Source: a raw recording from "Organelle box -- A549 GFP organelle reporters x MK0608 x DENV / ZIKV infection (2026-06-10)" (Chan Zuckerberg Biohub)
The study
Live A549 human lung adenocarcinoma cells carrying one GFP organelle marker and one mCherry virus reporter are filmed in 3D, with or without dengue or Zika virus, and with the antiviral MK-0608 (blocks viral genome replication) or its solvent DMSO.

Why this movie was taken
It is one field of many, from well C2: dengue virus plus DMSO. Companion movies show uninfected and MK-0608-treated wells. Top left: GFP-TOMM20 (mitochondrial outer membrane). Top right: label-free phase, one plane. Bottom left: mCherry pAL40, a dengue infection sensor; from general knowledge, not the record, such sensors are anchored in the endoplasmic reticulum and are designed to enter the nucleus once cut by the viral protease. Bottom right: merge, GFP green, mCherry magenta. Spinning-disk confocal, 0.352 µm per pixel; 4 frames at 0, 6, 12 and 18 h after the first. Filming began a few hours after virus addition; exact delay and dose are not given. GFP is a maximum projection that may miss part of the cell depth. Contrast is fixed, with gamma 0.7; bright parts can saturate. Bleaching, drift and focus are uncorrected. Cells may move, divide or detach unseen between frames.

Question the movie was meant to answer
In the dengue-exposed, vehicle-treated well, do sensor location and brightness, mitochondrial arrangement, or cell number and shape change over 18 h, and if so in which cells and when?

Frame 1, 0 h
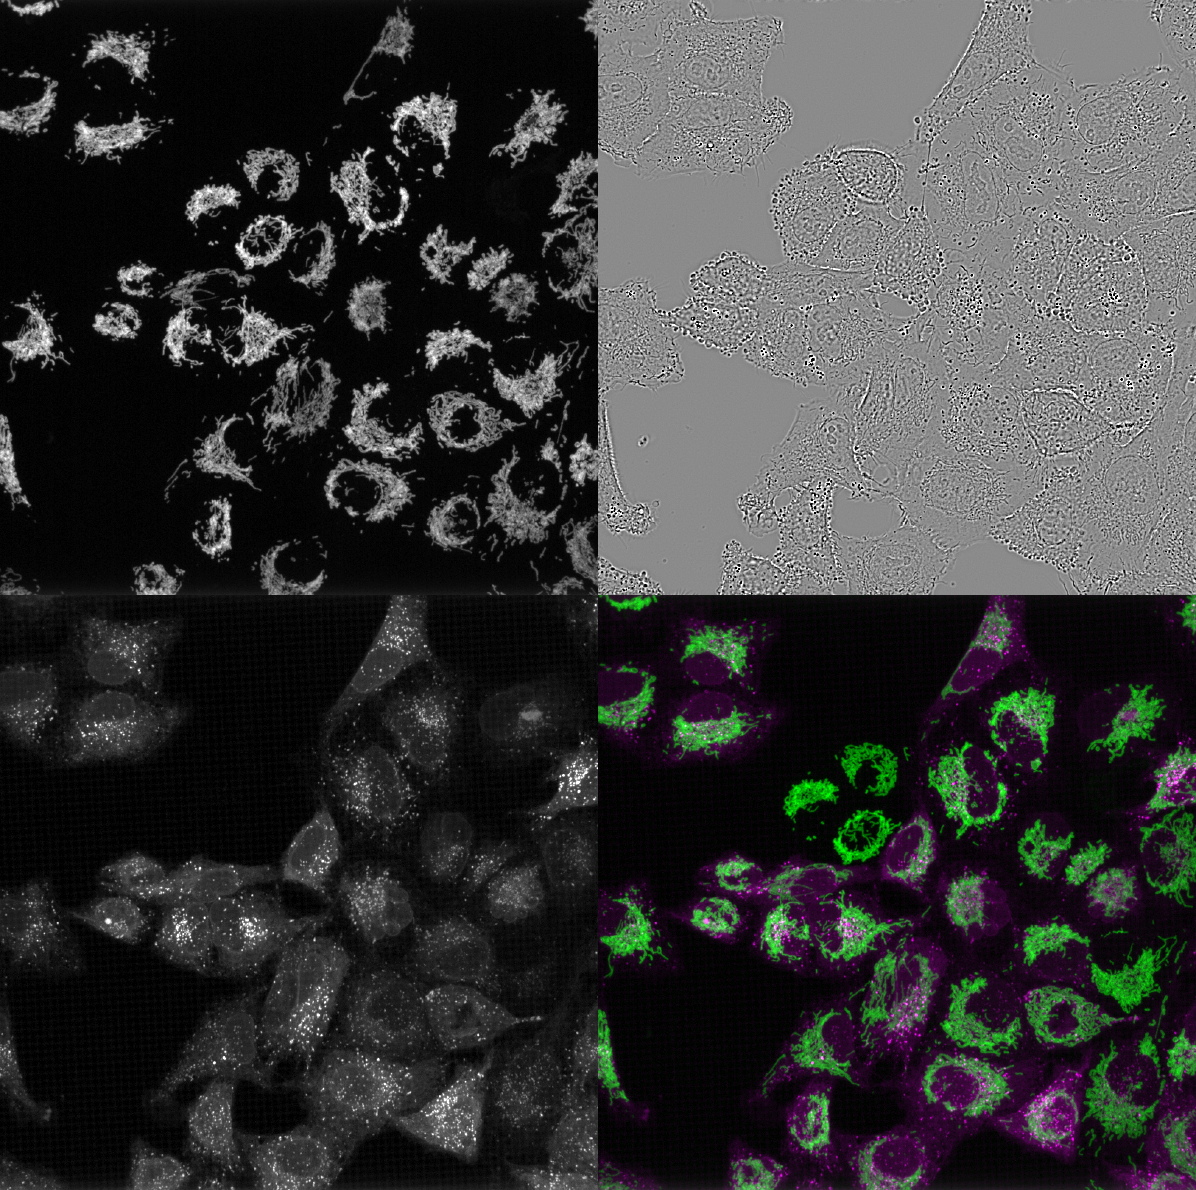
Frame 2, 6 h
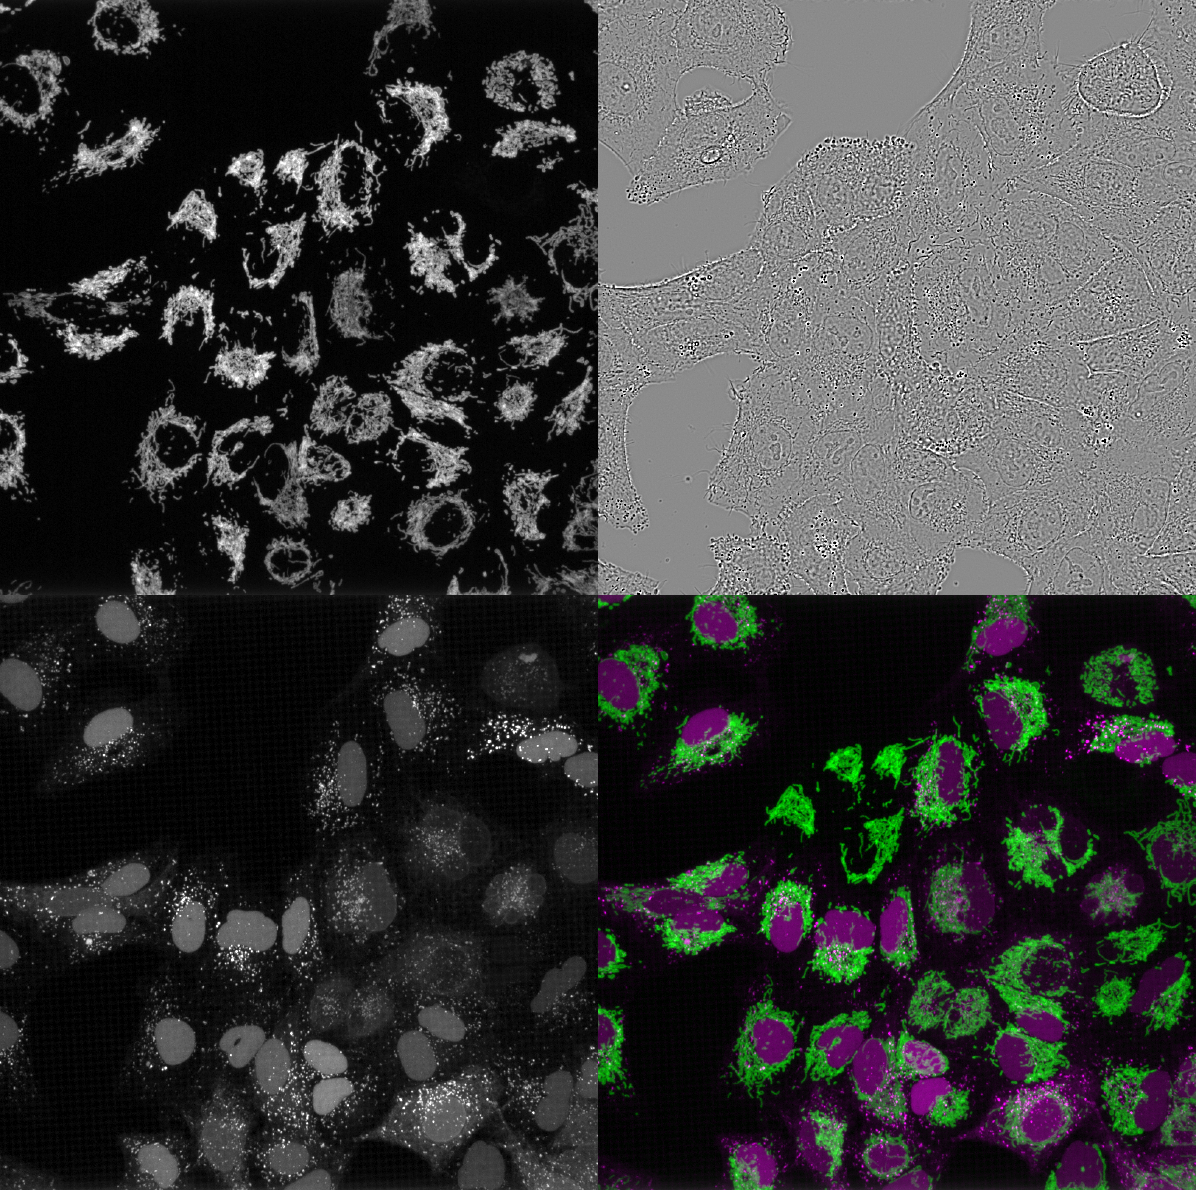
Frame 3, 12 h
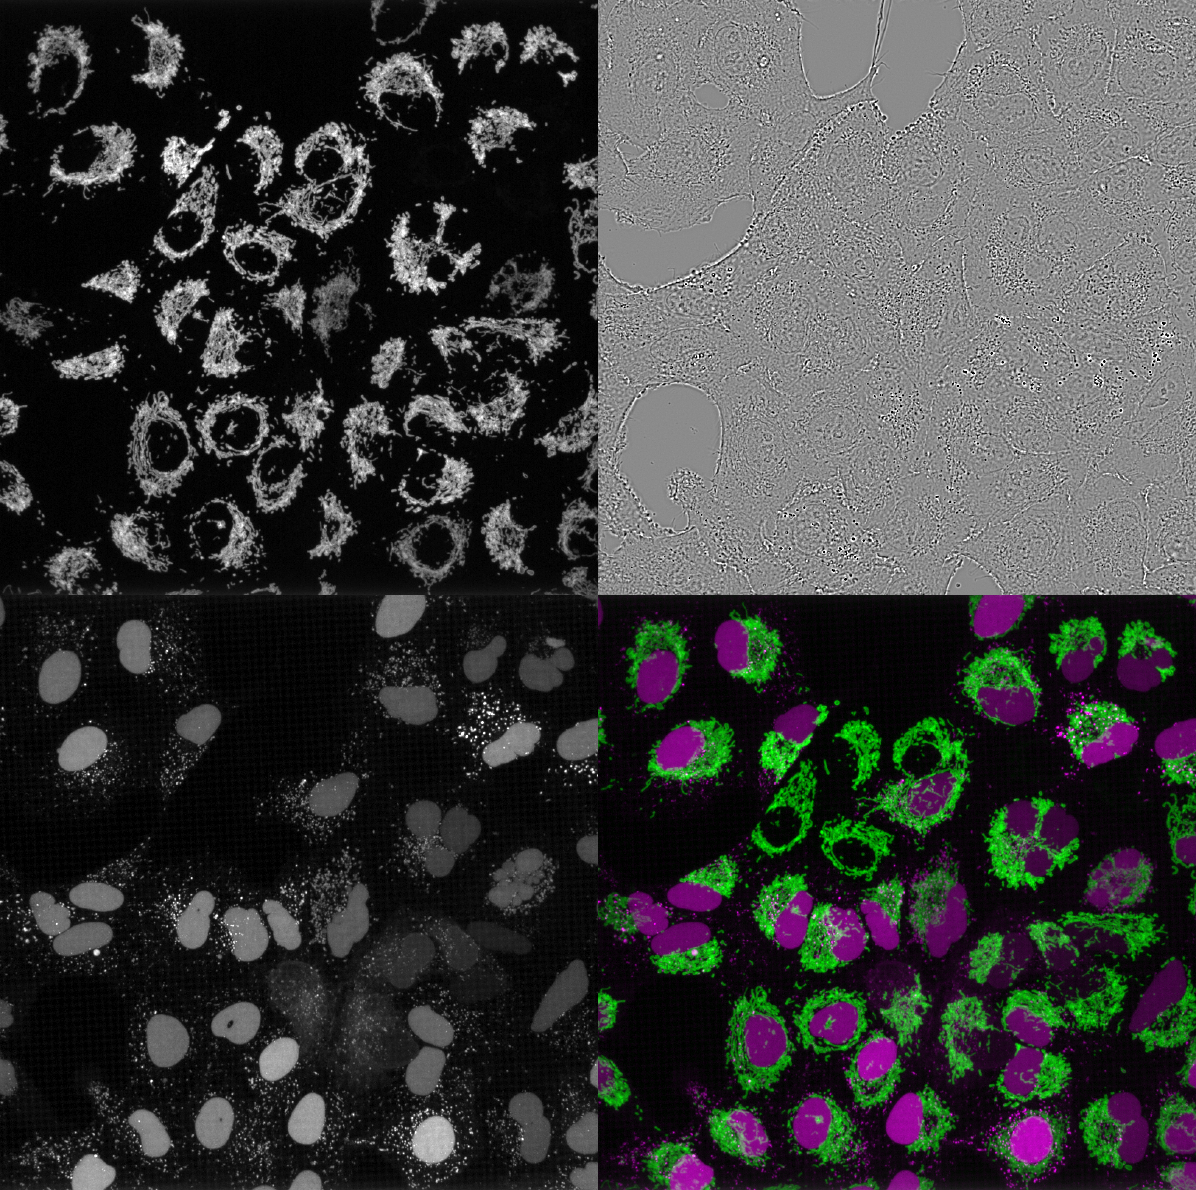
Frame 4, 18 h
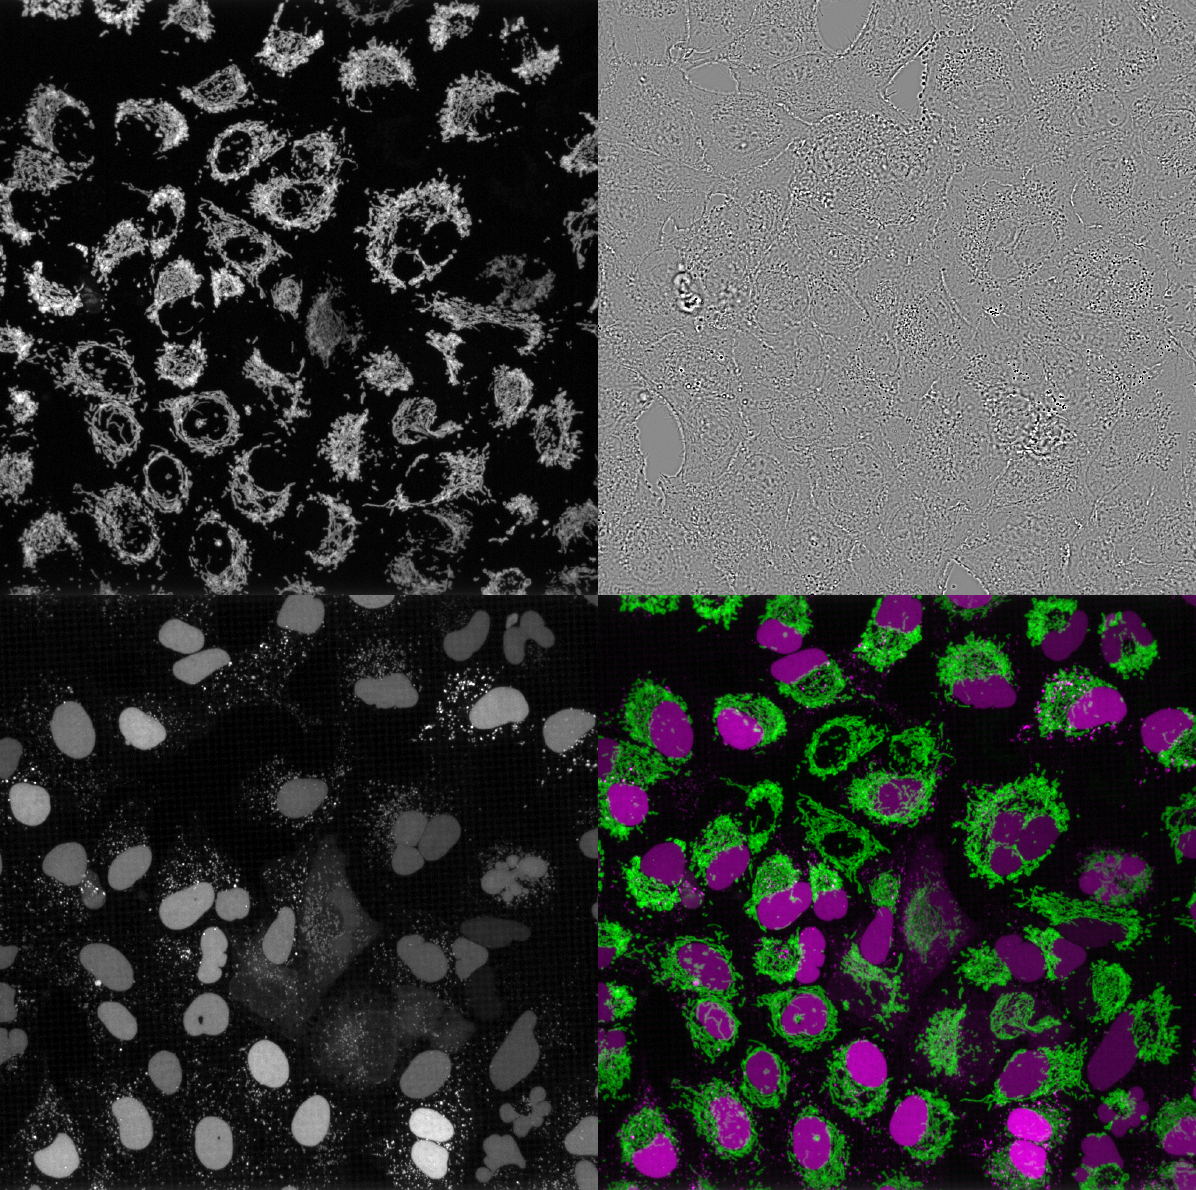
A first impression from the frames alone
A converted cell appears to return mCherry from nucleus to cytoplasm. Seen: a bright, indented nucleus at 12 h. At 18 h mCherry fills an angular, spread cytoplasm around a dimmer nucleus that keeps its outline, with faint TOMM20 at both times. Known: a cleaved sensor with an import signal should stay nuclear, and a mitotic cell would be rounded without a nuclear outline. Inference: the nuclear barrier or import may have failed in a cell that is still attached. This could be local envelope rupture, viral damage to pores or early death. If common, it would make late infected cells look uninfected. Mistaking one cell for another across the 6 h gap is the main alternative.

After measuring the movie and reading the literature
One infected cell's nuclear sensor leaks back out
In 1 flat, attached cell of 149 sensor-converted nuclei matched between 12 and 18 hours, the red infection sensor left the nucleus and filled the cell; the cause, whether a leaky nuclear wall, a recent division or early death, was not tested.

The observation holds for one cell; its cause is untested. No lamin, DNA, pore or death marker was filmed, frames are 6 h apart, and the uninfected field has no clearly converted nuclei to compare.

A cell with unusually faint TOMM20 can be followed through all four frames. Its sensor begins to enter the nucleus by 6 h and is strongly nuclear at 12 h. At 18 h the same mitochondrial patch sits in a flat, angular cell filled with mCherry around a dimmer crescent nucleus. The nuclear median fell from 55 to 29, the rest of the cell rose from 9 to 17, and the nuclear share dropped from 0.49 to 0.20, while the total changed only from 176k to 168k. Moving the cell outline by 4 pixels does not change the result. An earlier automatic nuclear mask was contaminated by puncta and is replaced.

Among 149 converted nuclei matched from 12 to 18 h in four dengue plus vehicle fields, brightness typically rose by 9-14%. Eight fell below 0.65; only this one was a flat cell. The others were rounded, edge, mismatched or granular objects. One further main-field cell, missed by the screen, became dim, lobed and granular, dying or dividing. Bleaching, focus and saturation do not explain a single reversal. The unstated mCherry projection could alter the ratio's size, but is unlikely to create redistribution.

A soluble import-tagged protein spreads when the envelope ruptures, pores leak, import weakens, or in mitosis or early death. Rounded cells in companion fields show that mitosis, probably, disperses this sensor. The target is flat with one nucleus, so I favour leak or import failure without mitosis at about 55%. Evidence against me: the ratio stayed near 2, which part-way re-import after an abnormal division would also give, and the visible nucleus shrank from 1576 to 1161 pixels, which suits early death. With 148 of 149 not doing this, general late pore failure is unlikely, and the worry that late infected cells look uninfected is not supported here. The MK-0608 field was only looked over.

The record has no paper. Cytoplasmic mCherry-NLS is an established sign of interphase rupture (PMC8657813); dengue and Zika damage to nucleoporins is known; the closest dengue sensor paper reports rising nuclear signal. What remains new is one apparent reversal of a dengue sensor in a flat cell: a caution for scoring, to be settled by fast imaging with lamin and DNA markers.

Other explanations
1. Recent or slipped mitosis with unfinished re-import, about 20%. For: rounded converted cells show dispersed sensor (C2_12 18 h, medians 14-17; C2_4 12 h, 13-19; C2_1 18 h, 25-27 against 17-21, after 62 against 3-5 at 12 h), and many lobed nuclei suggest abnormal divisions. N/C of about 2 would suit part-way re-import. Against: flat, one similar indented nucleus, no daughters. Not excluded by 6 h frames.
2. Early death, about 17%. For: visible nucleus shrank 1576 to 1161 px; in the same field another converted nucleus (430,425) gives way at 18 h to a dim, lobed, granular cell, sum 90k to 68k, dying or dividing, identity less sure. Apoptosis can open the barrier early (abstract). Against: target spread, not blebbing, mitochondria filamentous.
3. Mistaken identity or overlap, about 6%. For: 6 h gaps and a touching unconverted neighbour. Against: faint TOMM20 lineage, neighbours accounted for, conserved total, nuclear fall that overlap cannot cause.
4. Fusion or altered export, about 2%. Not tested; mitochondrial territories stay separate.
5. Projection, averaging or excerpting. The mCherry projection is not stated. A flatter or taller cell, or overlying cytoplasm, can shift projected N/C, and a single plane could miss part of the nucleus; this may inflate the size. It is unlikely to create diffuse fill across the whole cell while total is conserved. Resizing and gamma do not move signal between compartments. Sparse frames hide whether a mitosis intervened.
6. Bleaching, focus, saturation: rejected.

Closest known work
Nearest opened: PMC8657813 (passages), mCherry-NLS entering the cytoplasm marks transient interphase rupture, then recovers; HT1080, events enriched with reversine. Same readout and appearance; no virus.
PMC9640912 (opened, passages): FlavER, ER-anchored NLS reporter released by dengue protease, U2OS, every 20 min. Same sensor principle; reports rising nuclear signal, no reversal in passages read.
PMC7354628 (opened, passages): DENV and ZIKV alter nucleoporins and envelope in Huh-7; cites kidney-shaped nuclei with ZIKV. Same idea of a damaged barrier; no live loss of a converted sensor in the passages read.
Abstracts only: PMC7184752 (envelope leakiness in apoptosis); PMC8073804 and PMC13278737 (viral proteases and pores).
Left as new: one apparent reversal of a dengue protease sensor in a flat cell.

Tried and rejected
That the indented nucleus belongs to the left neighbour and the 18 h cell never converted: rejected. Plain nearest-nucleus matching gave many unmatched nuclei from ordinary movement; replaced by one-to-one matching with intensity, which finds the target and mitotic cells but also makes some mismatches and missed the main-field second cell. Low-N/C list at 18 h recovers the target (3.0 by ring; other methods 1.7-2.5). Automatic 18 h nuclear mask rejected as contaminated by puncta. Brief or fully recovered leaks would be missed. A check search was off-topic.

